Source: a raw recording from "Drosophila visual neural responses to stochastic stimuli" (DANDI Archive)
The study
The authors image neurons of the motion-detection circuit in the optic lobe of living fruit flies during visual stimulation. They manipulate single cell types to ask how input timing sets the speed tuning of the direction-selective T4 (light-edge) and T5 (dark-edge) cells.

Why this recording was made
It is one of many, not chosen for what it shows. In this female, tetanus toxin blocks synaptic output of the amacrine cell CT1, an inhibitory input to T4. T4 and T5 express GCaMP6f, brighter as calcium rises (two-photon, 930 nm). Left: fluorescence, fixed contrast. Right: dF/F against each pixel's 25th percentile, -99.8% (black) to +672.1% (white), so no change is dark grey. Clip: 0 to 59.69 s, 195 frames about 0.31 s apart, each averaging 4 raw frames (the first 780 of 12762). Times assume 13 Hz; the series header says 3 Hz. The stimulus shown and its times, and the scale, are not stored. Stored frames appear already motion-corrected; 154 raw frames shifted by over 8 px were moved back, so jumps and black margins may be artefacts. Stripes or uniform flicker are probably stray stimulus light. No structures are labelled; orientation may be rotated or mirrored.

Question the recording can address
With CT1 output blocked, does T4/T5 calcium change during the session, and if so where and when?

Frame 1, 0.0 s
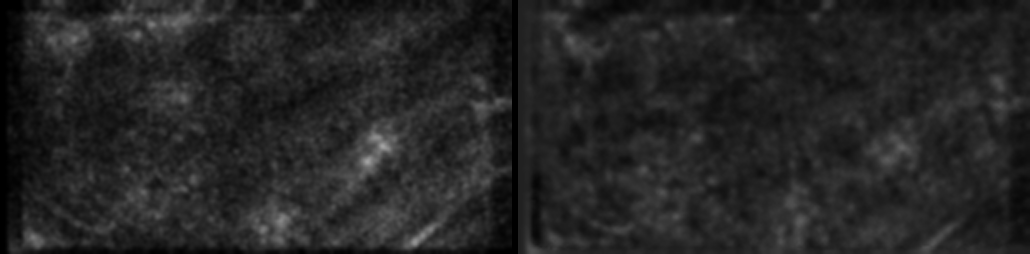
The axons and dendrites of T4 and T5, the first direction-selective cells in the fly's motion pathway, fill this slice of optic lobe. T4 dendrites lie in the innermost medulla and T5 dendrites in the outer lobula, and both send axons to four direction-tuned layers of the lobula plate. Each T4 compares excitation from Mi1 and Tm3 with spatially offset inhibition from Mi9, Mi4, C3 and CT1. In other work, CT1 is one large GABAergic cell whose terminals sit column by column in both neuropils, and it makes even more synapses onto T5 than onto T4 [PMC6338461], with strongly compartmentalised responses [PMC8371135]. Here tetanus toxin cleaves synaptobrevin in CT1, so it should still respond to light but release little transmitter. The test is how calcium behaves with that inhibition gone: T4 keeps Mi4, Mi9 and C3, while T5 loses a main inhibitory input.

At the start, calcium is low in most of the neurites: GCaMP6f is dim, and dF/F is near the no-change level. A few patches are modestly raised, the clearest within an oblique band of neuropil, with weaker ones elsewhere. These may be small groups of active terminals, or just densely labelled neurites in noise. The small spots in the close-up are too faint to call responses. Losing CT1 output has therefore not left the whole population visibly saturated with calcium, though without a control I cannot judge the baseline.

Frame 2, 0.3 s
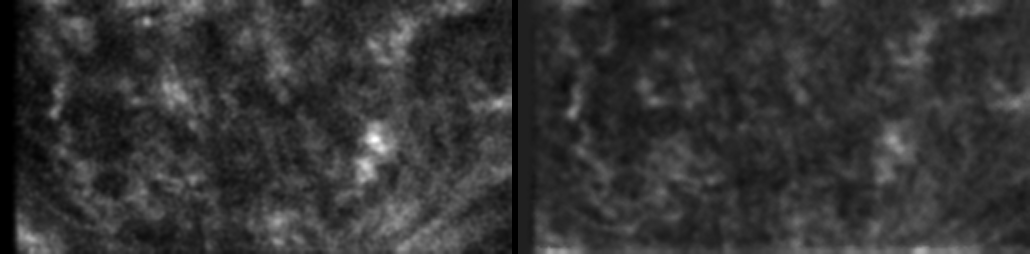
T4/T5 calcium appears to rise across much of the slice at once. Median fluorescence climbs by about a third in one step, and neurites with more than doubled signal go from about 1% to about 15% of the field. The raised sites include the group in the oblique band, a process near the tissue edge, a branched neurite above the band and fine neurites on the far side. The oblique-band patch persists with a brighter core, so it is probably a real cluster of terminals or dendrites from a few neighbouring columns. GCaMP6f can brighten within 0.3 s, so the timing fits depolarisation opening voltage-gated calcium channels, perhaps as the stimulus or scanning light begins.

Movement could explain part of the change, because the frame margins shift and new neurites may have entered the plane. The rise is also uneven: even the dimmest areas brighten, but by less than the labelled patches, and most stay well below the patches in dF/F. One step cannot show whether losing CT1 inhibition contributes.

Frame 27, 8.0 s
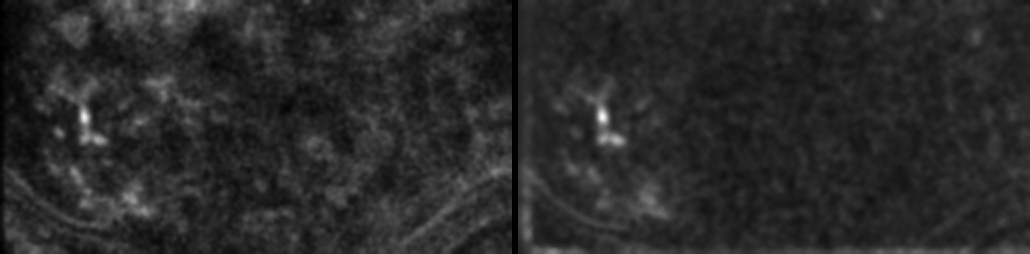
Small groups of T4/T5 neurites are now firing brief, separate calcium transients, each at a different site, after a broader rise has died away. That broad activity stays high to 0.6 s, when a process near the tissue edge and a branched neurite on the far side are brightest, and most of it decays by about 2 s; the oblique-band patch has faded by 1.5 s. A comb-like cluster then lights up at one border of the field from 5.2 s, peaking at 5.5 s, a patch far across the neuropil follows at 6.8 to 7.1 s, and now a fine branched process with weaker neighbours. The comb and the patch are each dim about 1.3 s before their peak and largely dim again about 1.3 s after. The rounded profile and curved fibres nearby stay roughly in place, so motion alone explains these poorly, and dF/F rises several-fold only locally.

T4/T5 are retinotopic, so a local stimulus crossing different receptive fields could drive this sequence; spontaneous activity is also possible, since stimulus times are missing. Each cluster is probably a terminal arbor or dendrites of a few columns. Without CT1 output, most neurites still stay quiet between these events, so activity remains spatially restricted, presumably through the remaining inputs and intrinsic thresholds.

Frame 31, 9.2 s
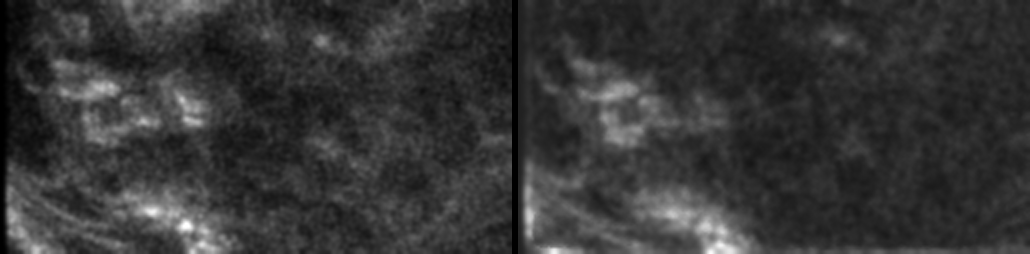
T4/T5 activity is now recruiting neighbouring neurites rather than staying at one site. The branched process holds its calcium from 8.0 to 8.9 s while two spots beside it light up at 8.3 s. A second, broader patch below, already faintly raised, brightens abruptly at 8.6 s, with a thin fibre along its flank. By 8.9 s both groups have gained active neurites on the side away from the nearby tissue edge, while most of the field stays quiet.

Similar progress in two places suggests an edge or bar crossing adjacent receptive fields, so successive columns depolarise; the two groups could be separate layers, or dendrites and axons of related cells. Spontaneous activity remains possible. Even without CT1 release, recruitment is local and staggered, though this cannot show whether it is broader than normal.

By 9.2 s the process loses its sharp outline and the curved fibres blur and shift, so movement may account for its dimming and some of the lower patch's spread.

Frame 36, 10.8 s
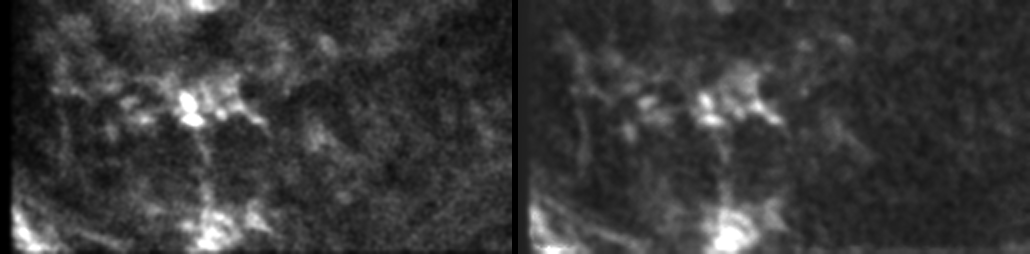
T4/T5 activity keeps moving away from the tissue edge, in step at both sites. In the upper group the first branched process loses most of its calcium by 9.8 s, a pair of compact spots stays bright from 9.5 s onward, and a branched cluster beyond them lights up at 10.5 to 10.8 s. In the lower group the nearer patch fades after 9.8 s while its farther neighbour stays strong. The neuropil is sharp again from 9.5 s, so the fading of the first process is probably real rather than blur.

A thin fibre now links the spots to the lower patch, faint at 9.8 s and nearly continuous by 10.5 s. This favours dendrites and lobula plate axon terminals of the same cells over two unrelated layers, although movement through the focal plane also affects how much of it shows. The ordered shift fits a stimulus crossing neighbouring columns. Without CT1 output, earlier sites still switch off within about a second.

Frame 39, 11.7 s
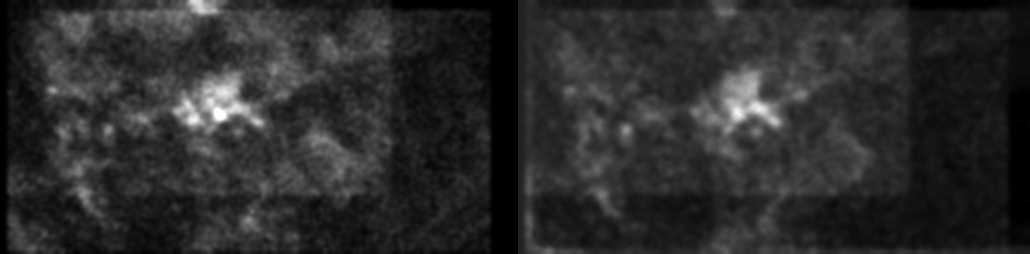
The T4/T5 response is completing its handover to the farther columns. The compact pair in the upper group loses much of its calcium by 11.1 s and more by 11.4 s, while the branched cluster beyond it stays strong. Because the neighbour holds steady, focus loss alone fits poorly; more likely, drive to those cells has ended and calcium is being cleared, with GCaMP6f's own slow decay setting part of the pace.

In the lower group the nearer patch also declines, leaving its farther neighbour about as bright by 11.4 s. The linking fibre fades with the pair, and a fainter one appears rising from that farther patch. This is what successive columns, each with its own dendrite-to-axon connection, would show, though the nearby curved fibres change too, so the plane may have shifted.

The lower group's sharp drop at 11.7 s is not reliable, because displaced frames with black margins enter that average. Without CT1 output, calcium still falls locally, but the branched cluster has stayed active for about a second.

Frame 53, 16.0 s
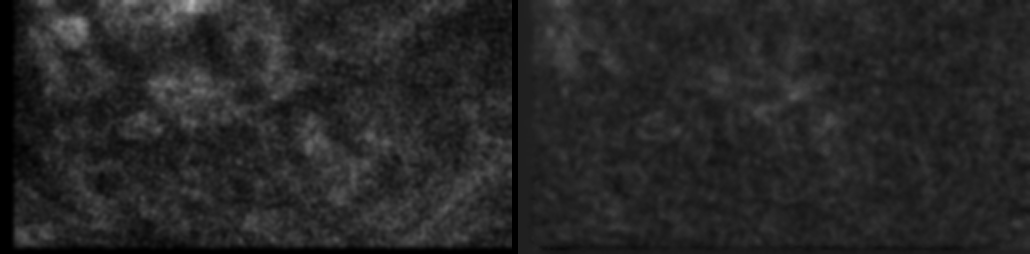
The T4/T5 response winds down, the lower group first, and calcium is close to baseline across the slice by 16.0 s. The lower group is weaker but still visible at 12.0 s; displaced averages hide it next, and it is gone in the first complete image at 12.9 s. The branched cluster stays strong at 12.3 s, has lost about half its dF/F by 12.9 s, and then lingers at a low plateau until 14.8 s. GCaMP6f decays in a fraction of a second, so the tail suggests weak continuing input or slow calcium clearance.

A farther neighbour is already active while the cluster is still bright: its dF/F peaks at 12.3 s, dips at 13.5 s, and rises again at 14.5 s. This extends the outward sequence by one step, but the return could be a second transient or a focus shift. Fine neurites near the tissue edge remain raised to 14 s, so recruitment is not a single clean sweep.

By 16.0 s the rounded profile is still bright while dF/F is low, which favours a real fall, but the frame margin shifts from 15.4 to 16.0 s and the neuropil is blurred, so part of the last drop may be movement. Without CT1 release, the remaining inhibition, loss of drive and calcium extrusion are apparently enough to bring most of the response down.

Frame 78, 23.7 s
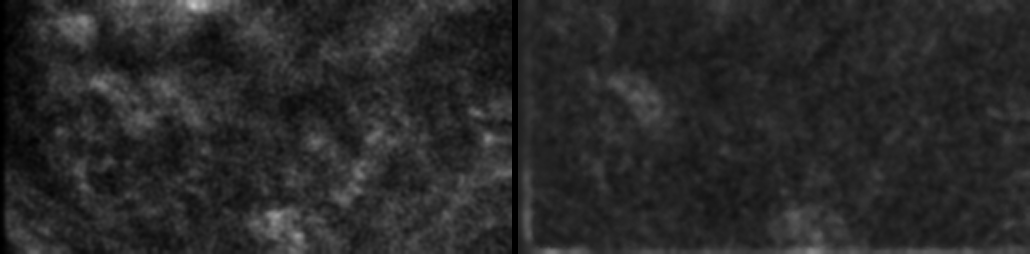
T4/T5 calcium first returns to sites used in the sweep, then goes back to brief, scattered transients. The branched cluster rises again at 16.3 s and is clear by 16.6 to 16.9 s, and its farther neighbour peaks at 17.2 s, where an oblique row of beaded neurites follows the border of a neuropil patch. These sites mostly lose calcium by 18.5 s. The return suggests that the low point at 16.0 s was partly blur, or that these columns received a second, weaker input. Fine spots and a thin fibre show weakly at 19.7 s, and the slice is almost quiet at 21.2 s. A curved, beaded chain near the tissue edge then brightens from 22.5 s, peaks at 23.1 s and fades by 23.7 s, as two separate patches become active.

The beads are probably boutons or dendritic swellings in neighbouring columns. The two patches could be dendrites and axons of related cells, but no fibre links them here. Changing local input or spontaneous activity could drive the sequence, and focus matters too, since the tissue is blurred at 21.2 s. Still, without CT1 release, activity remains local and mostly clears within one to two seconds.

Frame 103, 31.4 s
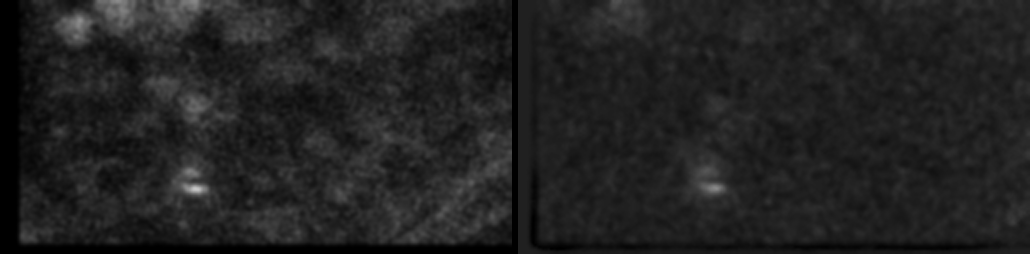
T4/T5 neurites go through a widely scattered activation, then fall nearly silent except for one site that fires again. A row of patches on the far lower side rises from about 24 s, branched neurites join by 24.9 s, and many separate patches are active at 25.5 to 25.8 s. This spread is comparable to the rise in the first half second, with more strongly raised sites. It is already shrinking at 26.2 s. By 27.7 s it has narrowed to a central cluster, a compact site below it and a few structures at the border with the rounded profiles, and most of the neuropil is quiet at 28.9 s. A wide-field or multi-edge stimulus reaching many columns could do this, as could a burst of spontaneous activity. Movement may add to it, since the tissue keeps drifting.

The compact site peaks at 28.0 s, is weak from 28.9 to 30.5 s, and flares again at 30.8 s, staying bright to 31.4 s while its neighbours stay dim. This suggests renewed input to a few cells, probably at boutons or dendritic swellings. The rounded profiles, possibly cell bodies, rise with the burst, peak near 26.2 s and fade over several seconds; slower somatic calcium clearance or drift into focus could explain that. Without CT1 release, even broad activity still ends within a few seconds.

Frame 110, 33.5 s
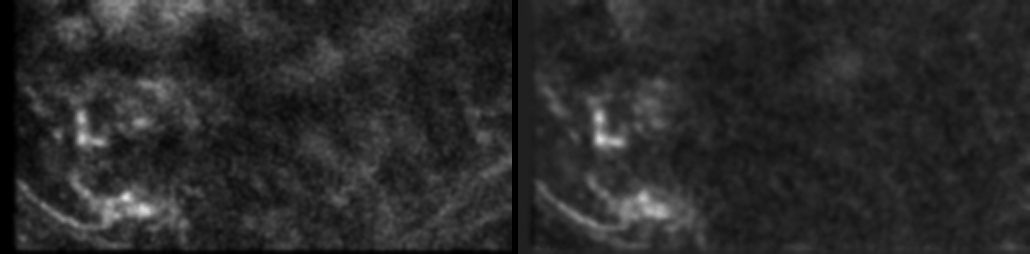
T4/T5 activity passes from the compact site and the branched cluster above it to cells nearer the tissue edge, again at two levels together. The compact site's two bands peak with the upper cluster at 32.0 s, then weaken, with the site nearly lost by 33.2 s. An L-shaped neurite appears at 33.2 s and strengthens by 33.5 s, as a broad lower patch and its curved fibres brighten sharply. The fibres were already faintly visible at 32.9 s, so they may be axons or neurites filling with calcium along their length.

The order repeats what happened before the first sweep: a patch at the same place as the compact site was active at 6.8 to 7.1 s, and the cells near the edge followed at 8.0 s. This handover therefore looks like the lead-in to another sweep, about 25 s after the first, which favours a repeated stimulus over spontaneous activity. The paired rise suggests dendrites and axon terminals of the same retinotopic columns. The rounded profiles stay near their places through 33.2 s, so drift alone is unlikely, though a focus shift may sharpen the fibres. Without CT1 release, activation remains local and sequential.

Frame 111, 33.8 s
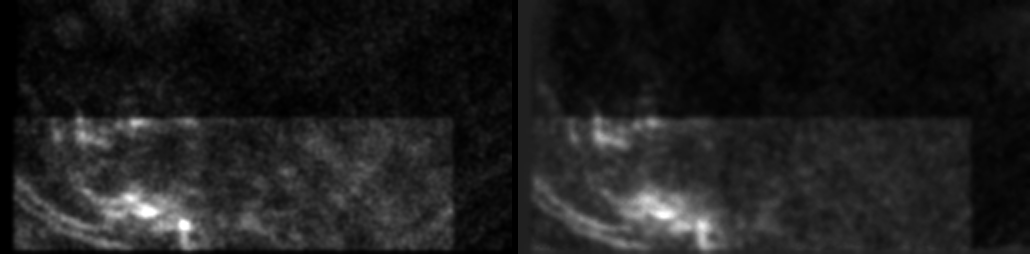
T4/T5 calcium appears to stay high in the lower group near the tissue edge and may be spreading to a neighbouring site. The broad lower patch keeps its place and its core brightens further, while a compact spot with a short stalk, barely distinguishable at 33.5 s, stands out beside it on the side away from the tissue edge. It could be a bouton or dendritic swelling in an adjacent column receiving its own input, rather than calcium diffusing across.

In the upper group, part of the L-shaped neurite and a small spot beside it remain visible. Their apparent weakening, and the abrupt darkness of the neuropil above, cannot be read as inactivation, because strongly displaced frames with black margins enter this average. Imperfect realignment could also explain the doubled look of the curved fibres and perhaps the new spot. Continued local activity without CT1 release is supported, but not a widespread shutdown or a firm new recruitment.

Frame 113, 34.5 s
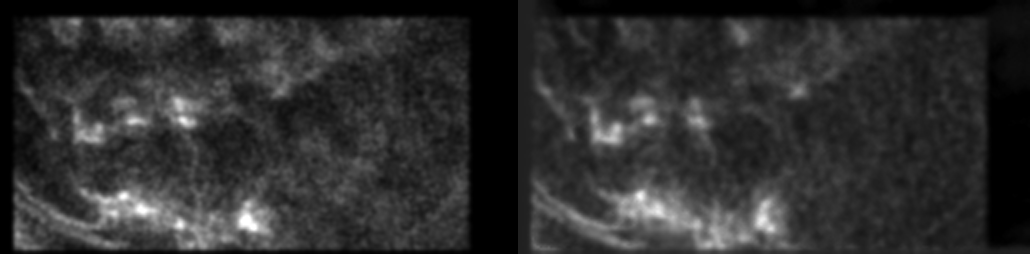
T4/T5 activity is moving outward again, away from the tissue edge at both levels. In the lower group a farther patch, barely visible at 33.8 s, brightens sharply by 34.2 s and becomes compact and stronger by 34.5 s, while the stalked spot beside the broad patch dims. That spot was still bright in the better-aligned 34.2 s image, so it was a real active neurite. Its fall is within reach of GCaMP6f decay once drive stops, though a small focus shift may contribute.

In the upper group the L-shaped neurite stays active with two compact sites beyond it, though the black margin hid when they switched on. A thin fibre runs from the farther pair toward the lower group, again suggesting dendrites and axon terminals of the same cells.

This resembles the sweep at 9 to 11 s in both its sites and its order, about 25 s later, so a repeated moving stimulus is the likeliest cause. The broad lower patch near the edge has not yet declined, so recruitment is running ahead of switch-off. Without CT1 release, column-by-column recruitment persists.

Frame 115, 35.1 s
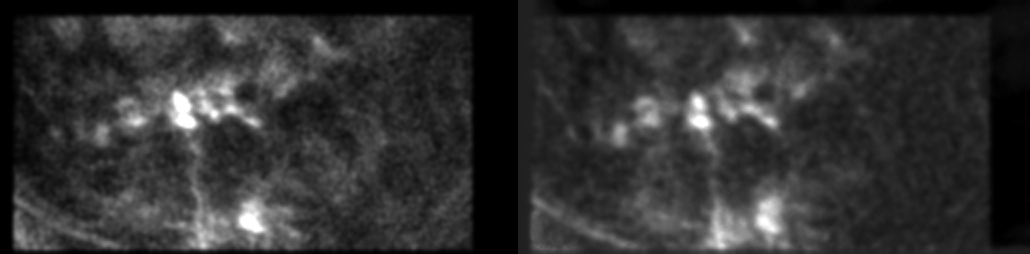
T4/T5 activity completes the outward handover at both levels. In the upper group the L-shaped neurite loses calcium step by step, while the compact pair beyond it climbs to the strongest signal there and a branched process farther out, faint at 34.8 s, is bright by 35.1 s. In the lower group the broad patch near the tissue edge has lost about a quarter of its dF/F by 34.8 s, while the curved fibres beside it are still sharp, so that first decline is probably real. By 35.1 s it has lost more than half, but those fibres blur, so a focus shift may exaggerate this larger step. The farther lower patch stays strong.

The thin fibre between the pair and the lower group becomes nearly continuous as the pair brightens, supporting dendrites and axon terminals of the same cells. The pair, fibre and branched process closely resemble those active at 9 to 11 s, in the same order, which favours a repeated moving stimulus. Without CT1 release, trailing sites still decline within about half a second.

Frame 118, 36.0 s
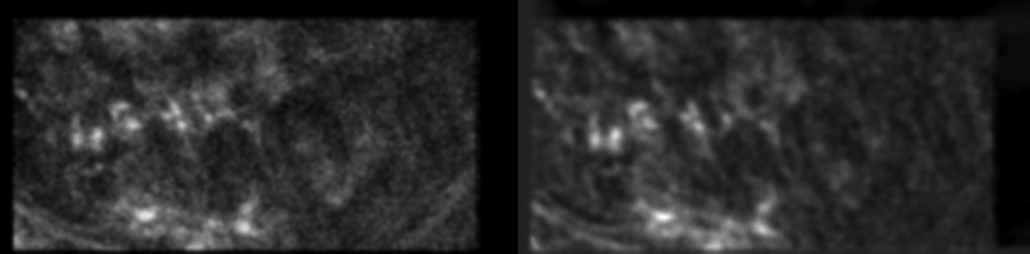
T4/T5 calcium is falling in the columns that led the outward sweep, while sites nearer the tissue edge regain it at both levels. In the upper group the compact pair stays strong to 35.4 s, drops sharply by 35.7 s and weakens further by 36.0 s. The branched process fades with it, and no farther site takes over. The linking fibre is nearly continuous at 35.4 s but only a stub at 36.0 s; losing signal with its pair again fits one set of cells, whose dendrites and axons lose drive together.

Toward the tissue edge, a second spot joins a faint neighbour by 35.7 s, and the lower patch beside the curved fibres rebrightens by 36.0 s. A stimulus re-entering those receptive fields or reversing could do this; spontaneous activity is possible. However, the tissue's changed texture at 36.0 s suggests a plane shift, which probably exaggerates both loss and gain. Without CT1 release, local activity still switches off within about half a second.

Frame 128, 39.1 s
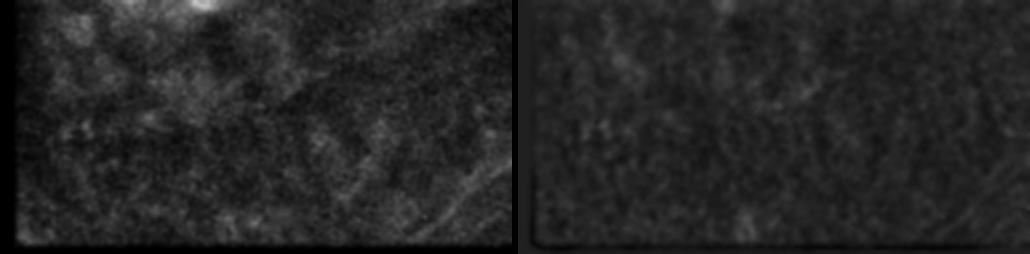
T4/T5 activity near the tissue edge dies away, leaving weaker calcium in the farther columns before the slice returns close to baseline. The two spots of the upper group shrink by 36.6 s and merge into diffuse neuropil by 37.5 s, and the lower patch is lost over the same second. Meanwhile fine neurites across the upper neuropil are modestly raised from 36.6 to 37.5 s. The branched site holds a weak plateau, and its farther neighbour peaks at 37.2 s, at about two-thirds of its height in the first sweep. This pattern resembles the tail of that sweep, from about 12 to 15 s, so it is probably the weak outer end of the same response rather than a new one. A small central cluster is still active at 38.2 s, and one lower site lingers weakly to 39.1 s, probably from residual input or calcium still being cleared.

Displaced averages and shifting margins through 37.8 s distort the fine texture and probably speed the apparent loss. Still, the V-shaped neuropil stays visible in place while dF/F falls, which supports a real decline in calcium. The bright structure at the upper border and the oblique far-side fibres are probably not new responses, since dF/F is low at both by 39.1 s. Without CT1 release, the slice again quietens within about two to three seconds.

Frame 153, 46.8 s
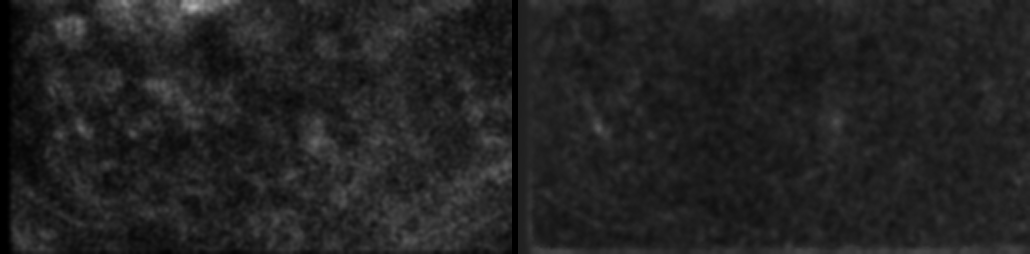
Most T4/T5 neurites stay quiet, with small local exceptions near the tissue edge. A thin process ending in a compact swelling comes and goes: it is clear at 40.3 s, missing at 40.6 s, bright from 41.2 to 43.1 s, lost by 43.7 s, absent at 45.2 s, back at 45.8 s and weak by 46.8 s. The swelling is probably a bouton or dendritic branch point of one or a few cells. A row of compact spots just beyond it lights up at 42.2 s and is gone by 43.1 s, a short transient in neighbouring neurites. A lower site rises weakly at 42.5 to 43.1 s, and a diffuse patch is faintly raised at 46.8 s.

Repeated small calcium entries could explain the process, but losses within one image interval are faster than GCaMP6f should decay, so the neurite probably also moves in and out of the plane. A beaded chain near the edge at 44.0 to 44.6 s resembles the one at 23 s. Those images are displaced, so neither its rise nor its doubled look is secure. The spots at 42.2 s are better evidence for real activity, because the tissue around them changes little.

No sweep follows, so a strong driving stimulus was probably absent, and blocking CT1 release does not keep the population active.

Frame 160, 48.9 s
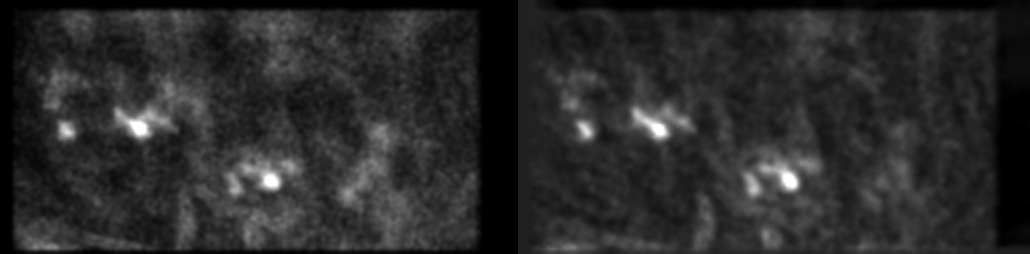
T4/T5 neurites break the quiet with a fast, strong local response. A diffuse central cluster rises weakly at 47.4 to 47.7 s, with a faint site below it. A branched cluster nearer the tissue edge, undetectable at 47.7 s, is clear at 48.0 s and intensely bright by 48.3 s, when the lower group begins to rise. These starts precede the obvious change in tissue texture and margins at 48.6 s, so they are probably real calcium entry as excitatory input depolarises a few columns. The branched cluster lies where the row of spots fired at 42.2 s. A faint far site, raised at 48.0 s, has mostly faded by 48.3 s.

The lower group then becomes compact and strong, and a spot nearer the tissue edge appears at 48.6 s and brightens by 48.9 s as the upper cluster dims slightly. The lower group's lag could reflect T4 versus T5 timing or different receptive fields rather than dendrite and axon of the same cells. Recruitment toward the edge would oppose the earlier sweeps, but a plane shift may have revealed that spot. Without CT1 release, the cells can still move from near-silence to strong, local activity within a second.

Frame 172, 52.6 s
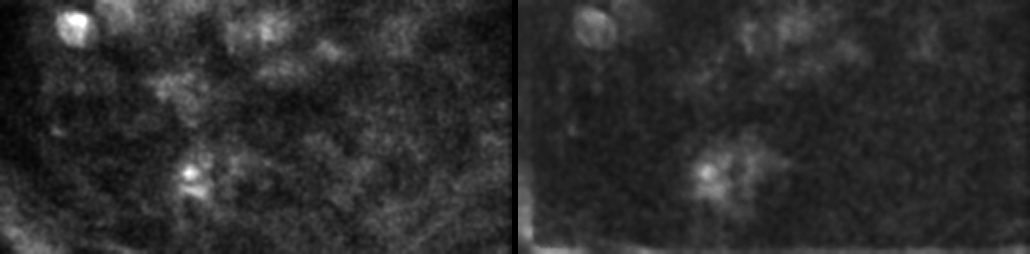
The strong T4/T5 response collapses within about a second, leaving weaker activity mainly in the lower group. The upper cluster loses most of its signal by 49.5 s and is barely visible by 50.2 s. The spot nearer the tissue edge remains active to 50.5 s before fading, so it was probably a truly active neurite, perhaps in a column whose input arrived later. Loss of drive and calcium clearance could explain both declines, but the margins and texture change, so the plane shift likely steepens them.

The lower group flares again at 50.5 s, stays moderately raised, and by 52.3 to 52.6 s has a compact bright core, suggesting renewed local input to a few terminals or dendrites. That core lies where the compact site fired at 27 to 28 s, about 25 s earlier. Another upper branched cluster appears at 50.8 to 51.4 s, but its dF/F is only weakly raised; it may be labelled tissue entering focus. The rounded profile, possibly a cell body, brightens from 50.8 to 52.0 s, as it did around the scattered burst near 25.5 s. Slow somatic calcium or stimulus-timed movement would both recur in this way, so drift alone is not the obvious reading. Without CT1 release, strong activity is again brief, with a weak local remainder.

